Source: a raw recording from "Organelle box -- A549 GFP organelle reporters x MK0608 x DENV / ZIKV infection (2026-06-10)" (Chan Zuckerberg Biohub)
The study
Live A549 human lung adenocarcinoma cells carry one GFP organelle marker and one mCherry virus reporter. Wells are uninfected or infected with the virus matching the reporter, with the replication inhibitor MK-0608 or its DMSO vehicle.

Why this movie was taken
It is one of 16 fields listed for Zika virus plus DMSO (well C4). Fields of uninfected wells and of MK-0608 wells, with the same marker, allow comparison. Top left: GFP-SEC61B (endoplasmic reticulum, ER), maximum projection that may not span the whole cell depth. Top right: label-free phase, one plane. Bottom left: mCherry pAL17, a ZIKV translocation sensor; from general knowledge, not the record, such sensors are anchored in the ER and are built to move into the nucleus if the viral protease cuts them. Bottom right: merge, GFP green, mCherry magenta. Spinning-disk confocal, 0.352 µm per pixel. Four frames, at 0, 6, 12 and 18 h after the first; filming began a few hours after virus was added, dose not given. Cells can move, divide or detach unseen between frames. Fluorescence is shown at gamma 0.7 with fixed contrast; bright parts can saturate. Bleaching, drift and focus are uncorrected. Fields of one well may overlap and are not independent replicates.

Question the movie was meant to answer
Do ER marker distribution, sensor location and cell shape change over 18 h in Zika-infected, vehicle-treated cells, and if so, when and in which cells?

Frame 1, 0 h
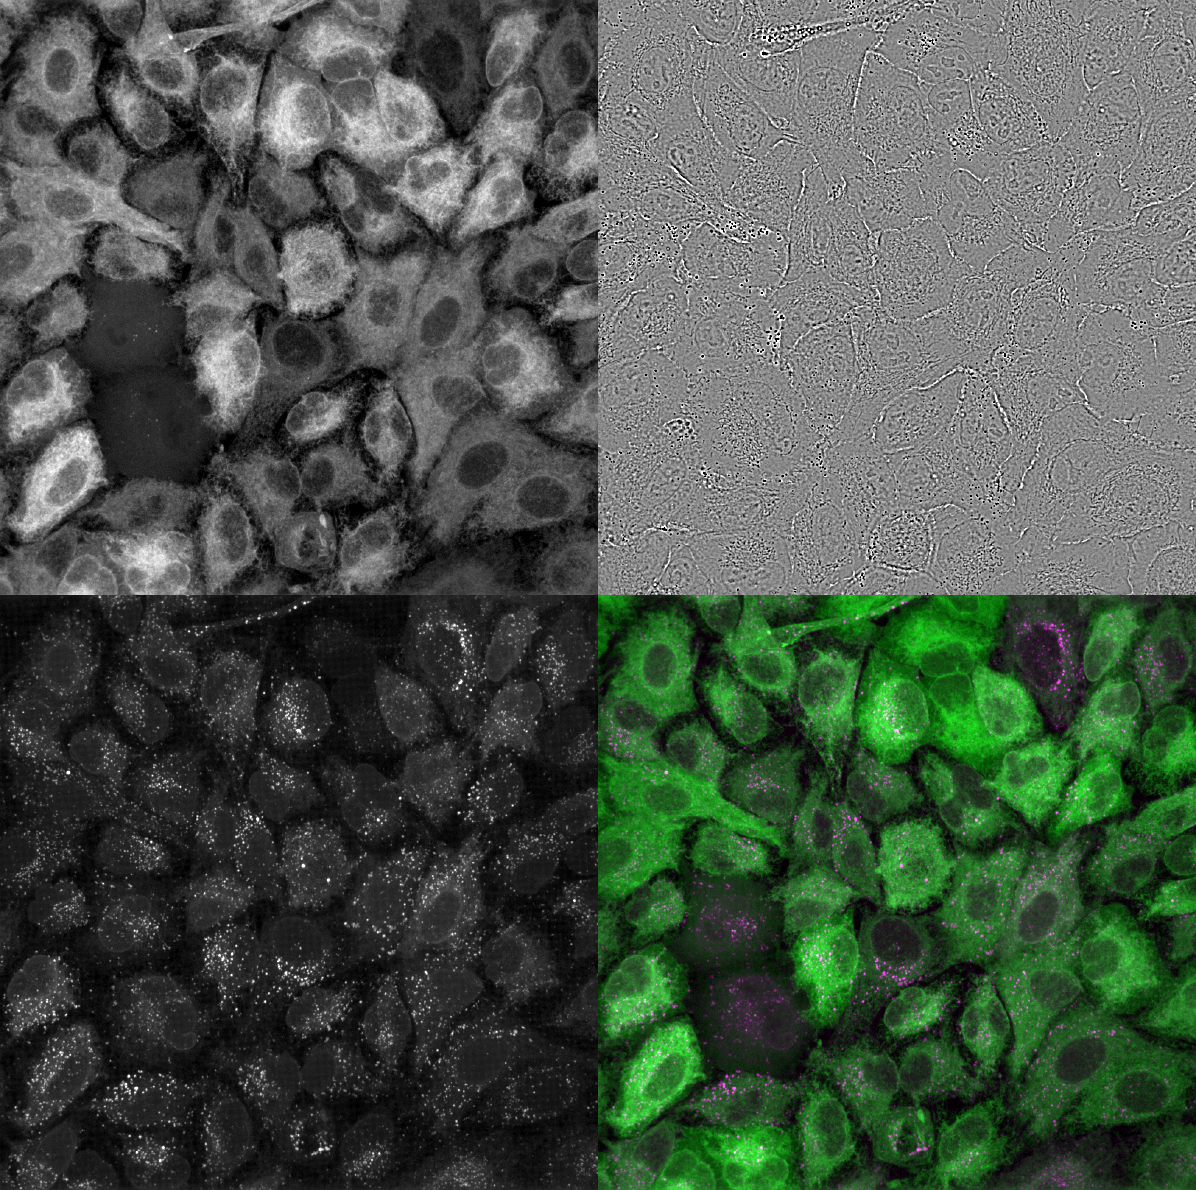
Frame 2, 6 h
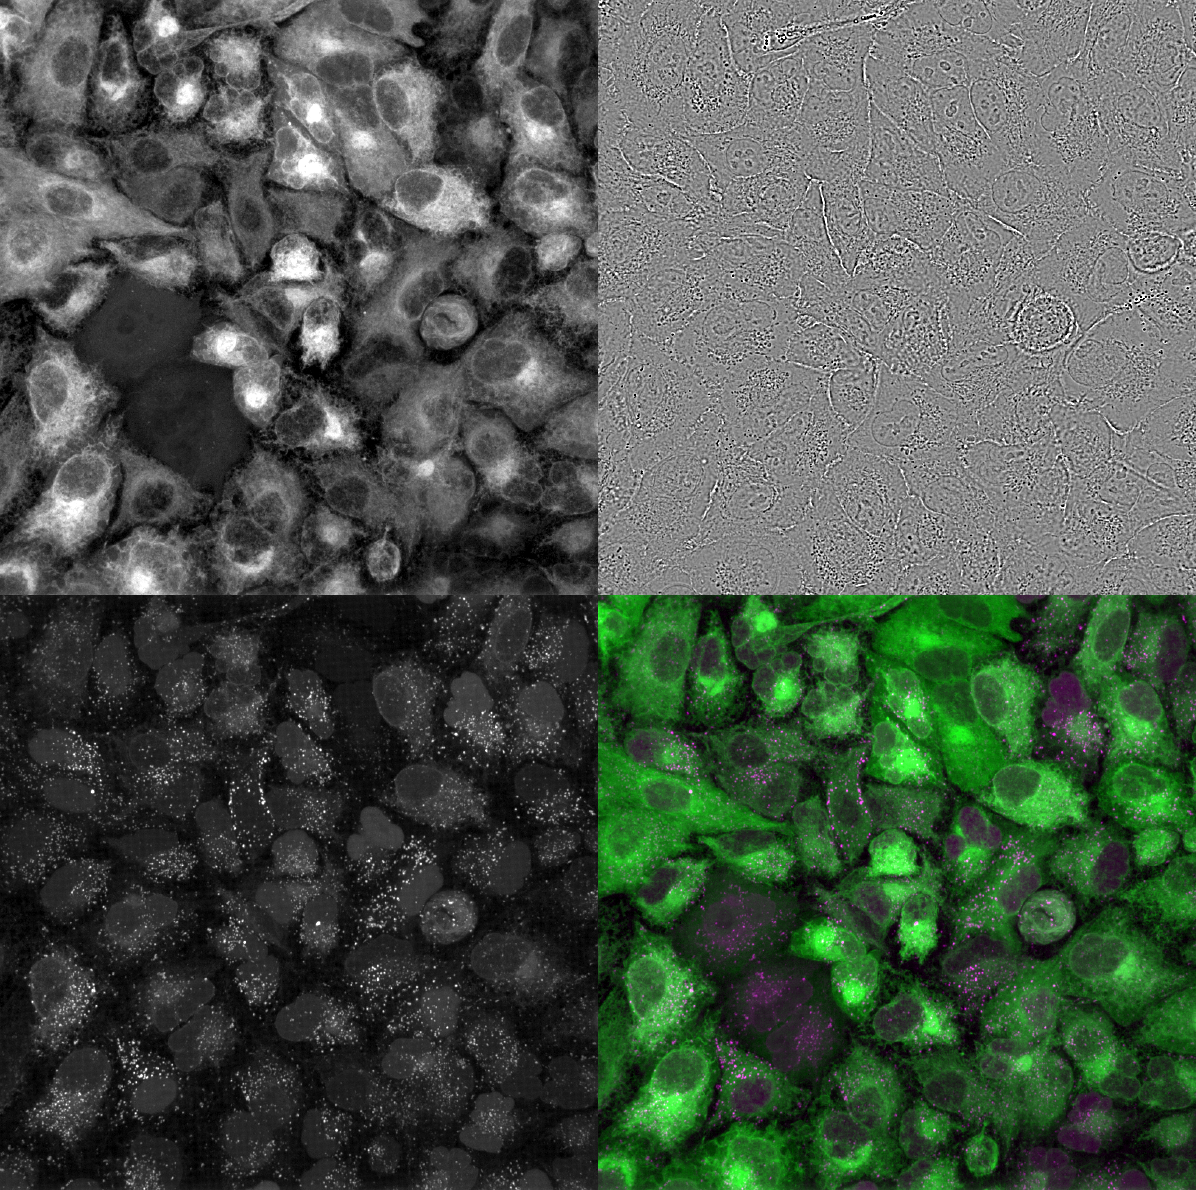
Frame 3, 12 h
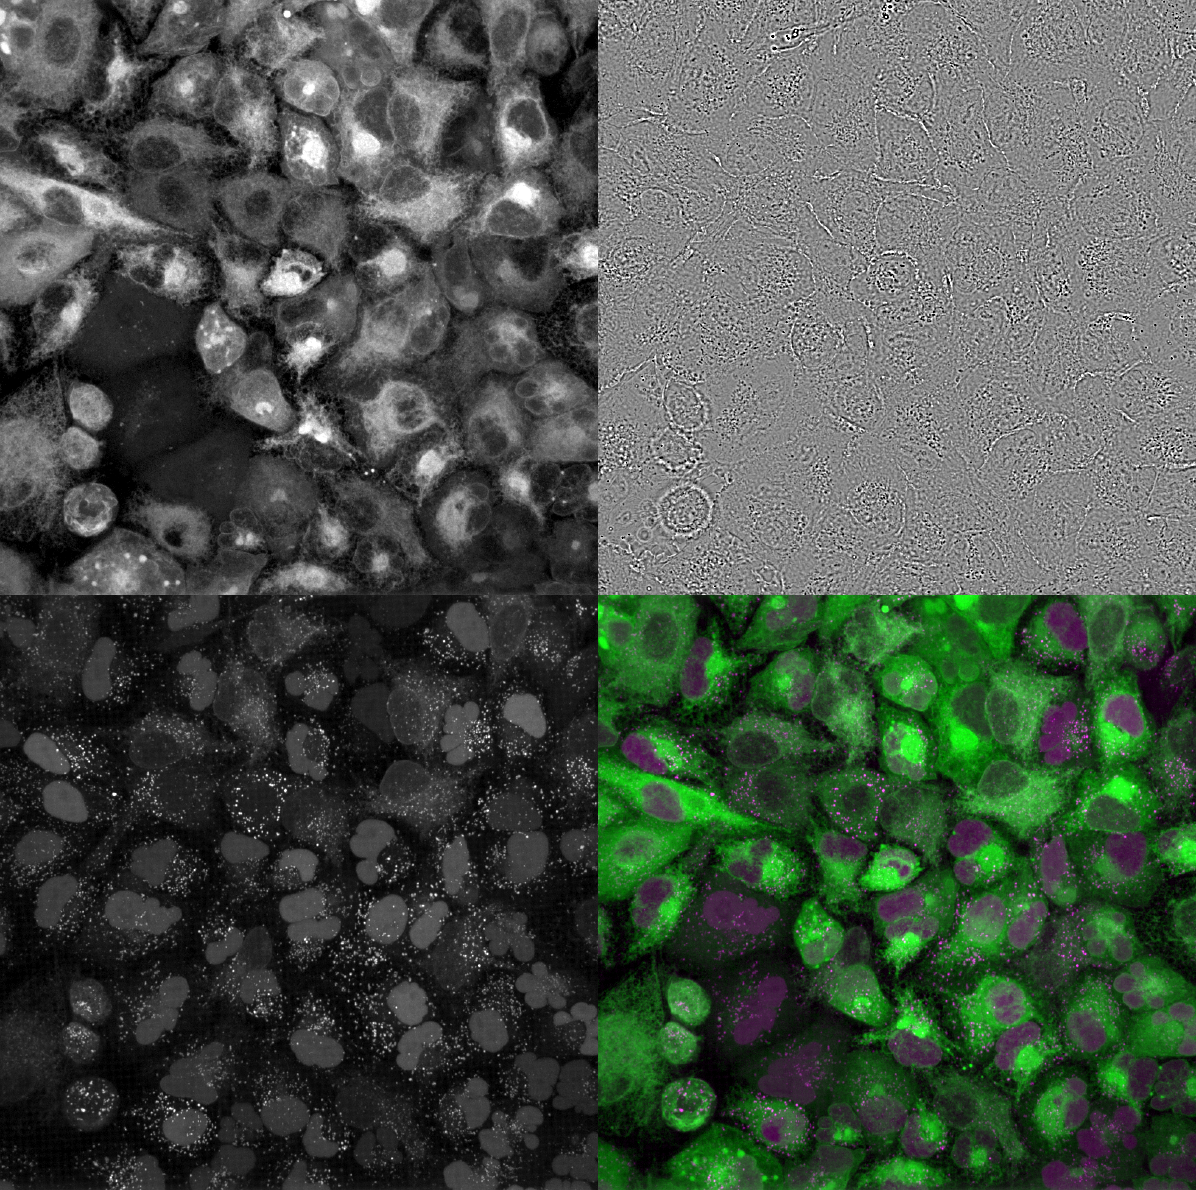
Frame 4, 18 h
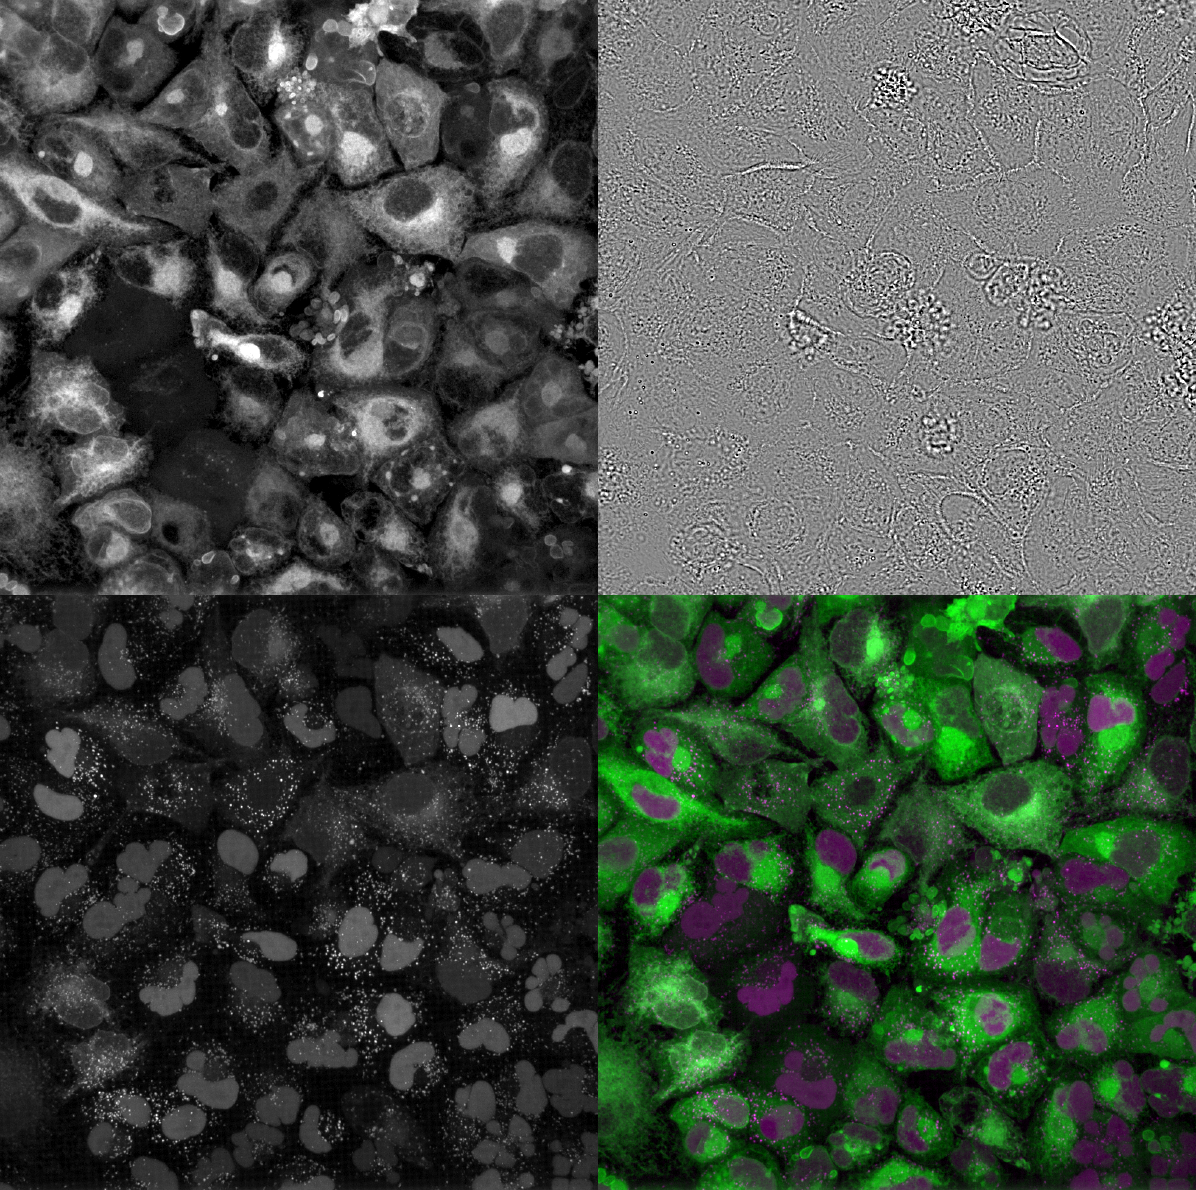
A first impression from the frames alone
Sensor entry and ER compaction come apart in both directions. The spindle cell has an mCherry-filled nucleus at 12 and 18 h, yet its SEC61B stays spread with no compact body. The broad cell gathers bright ER beside its nucleus by 6 h and keeps it to 18 h, but the nucleus stays dark and the ER never condenses into a sharp body. Seen in frames, assuming each cell keeps its identity (both barely move). Inference: protease activity and ER folding may be separable steps with different thresholds, rather than one sequence. In the broad cell, replication may have stalled, or the gathered ER may be ordinary ER in a thick region.

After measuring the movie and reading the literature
Apparent sensor and ER mismatch is not established
Two cells in a Zika-infected culture seemed to show a viral protease sensor and ER reshaping coming apart, but one probably does carry an ER body beside its nucleus and nothing shows that the other is infected, so the separation is not demonstrated.

What could not be tested comes first. No z-stack, viral stain or finer time-lapse exists for these cells, so infection state and depth are unknown. My population test also failed. Compact ER near sensor-filled nuclei is no commoner than when the same masks are laid on flipped images in the main field (22/24 against 66/72), and the excess in the other fields is small or absent. I therefore make no claim that the two changes go together across the sheet.

The first reader compared two cells. In the spindle cell the sensor enters the nucleus (ratio 0.91, 1.70, 5.72, 7.04 over 18 h); in the broad cell it does not (1.06 to 0.84). Both sensor readings stand.

The ER readings are weaker. The spindle cell shows a bounded, bright-rimmed oval beside its nucleus at 12 h and at 18 h a smooth ER lobe in the hollow of a bent nucleus, whose solidity falls from 0.98 to 0.92. That makes 'no compact body' doubtful. Against me, its blob score is below the uninfected threshold at 12 h (0.61 against 0.78) and little above it at 18 h (0.88). The maximum projection may merge or omit layers, so the oval may be a fold and a body may be hidden.

The broad cell's gathered ER at 6 h is ordinary: about half of 89 uninfected detections score as high. Its 18 h crescent is not ordinary on blob score (1.02; the best genuine uninfected crescent inspected scores 0.84), though 7% of controls match it on max/median. Sensor and SEC61B still coincide there (r=0.97), as expected before cleavage or without virus. Two similar cells occur in two other fields of the same well.

Some evidence favours separation in one direction. At least two sensor-filled cells elsewhere, in C4_6 and C4_7, have ER ringing the nucleus and no sharp body. They could be early stages. They do not rescue the two-way claim from the two cells named.

The record contains no analysis. The nearest opened paper, PMC9640912, follows protease sensor and ER together in live dengue-infected cells and reports correlation. PMC10754076 names infected cells without ER clusters. PMC13517270 shows protease-dead NS3 still compacts ER. That the two are separable in principle is therefore known; only their order in single live Zika-infected cells remains, and 6 h frames cannot settle it.

Verdict: sensor states seen; spindle's missing body doubtful; broad cell unexplained at 18 h; separable thresholds untested (inference).

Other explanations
1) Early infection: the broad cell's ER gathers before detectable cleavage (about 20%). For: unusual 18 h crescent, two look-alikes in C4. Against: film ends, no viral stain.
2) True separation, sensor release without a compact body, at least in some cells (about 10%). For: two ring-type filled cells in C4_6 and C4_7. Against: they may be early; the spindle is a poor example. In both directions, as proposed: under 5%.
3) Stalled replication or cleavage-resistant sensor in the broad cell (about 5%): not testable.
4) Thickness or projection: could produce part of either appearance, since GFP is a maximum projection that may omit depth; both channels are ER-anchored, so their co-increase does not separate thickness from ER concentration. Overlaps with the best explanation.
5) Saturation: excluded.

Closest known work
PMC9640912 (opened), nearest: live ER-anchored protease reporter plus ER marker in DENV-infected U2OS, every 20 min; nuclear reporter correlates with perinuclear ER signal; ZIKV protease also cleaves it. Differs in virus, cell line; no uncoupled cells in the passages read.
PMC10754076 (opened): ZIKV concentrates ER in perinuclear compartments in >80% of infected cells at 32 hpi; infected cells with multiple clusters or with normal, unclustered ER are named categories; a perinuclear region of uninfected cells already holds 26.7% of ER. No protease sensor in the passages read.
PMC13517270 (opened): NS3 alone, including protease-dead S135A, builds a compact juxtanuclear ER structure, so ER compaction without protease activity is already shown in transfected cells; MR766 compartments are toroidal 96% of the time. Fixed cells.
PMC8699624 (abstract only): toroidal ZIKV viroplasm, resembling the spindle oval.
PMC7039541 (not available): protease-activated reporter.
Left as new: only the order of events in single live ZIKV-infected cells, not resolved here.

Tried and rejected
Population blob score. Filled nuclei above the uninfected threshold at 18 h: 22/24, 22/25, 11/13, 16/21 (C4_12, C4_7, C4_6, C4_11), 13/19 in D4_14. Same masks on flipped GFP: 66/72, 63/75, 25/39, 55/63, 33/57. The score picks up neighbours' bodies in crowded fields, so these counts are withdrawn as evidence that the two changes go together. 'Unfilled but compact' counts (11/17, 13/17, 8/16 at 6 h in C4_12, C4_7, C4_11) were rejected because a gallery showed mostly gaps, part-nuclei and neighbours' bodies. mCherry-only segmentation was dropped because puncta merged with nuclei. Uninfected percentiles use the same imperfect segmentation; the two highest control scores are neighbour bleed. D4_14 N/C medians are NaN (zero-background rings); counts only.

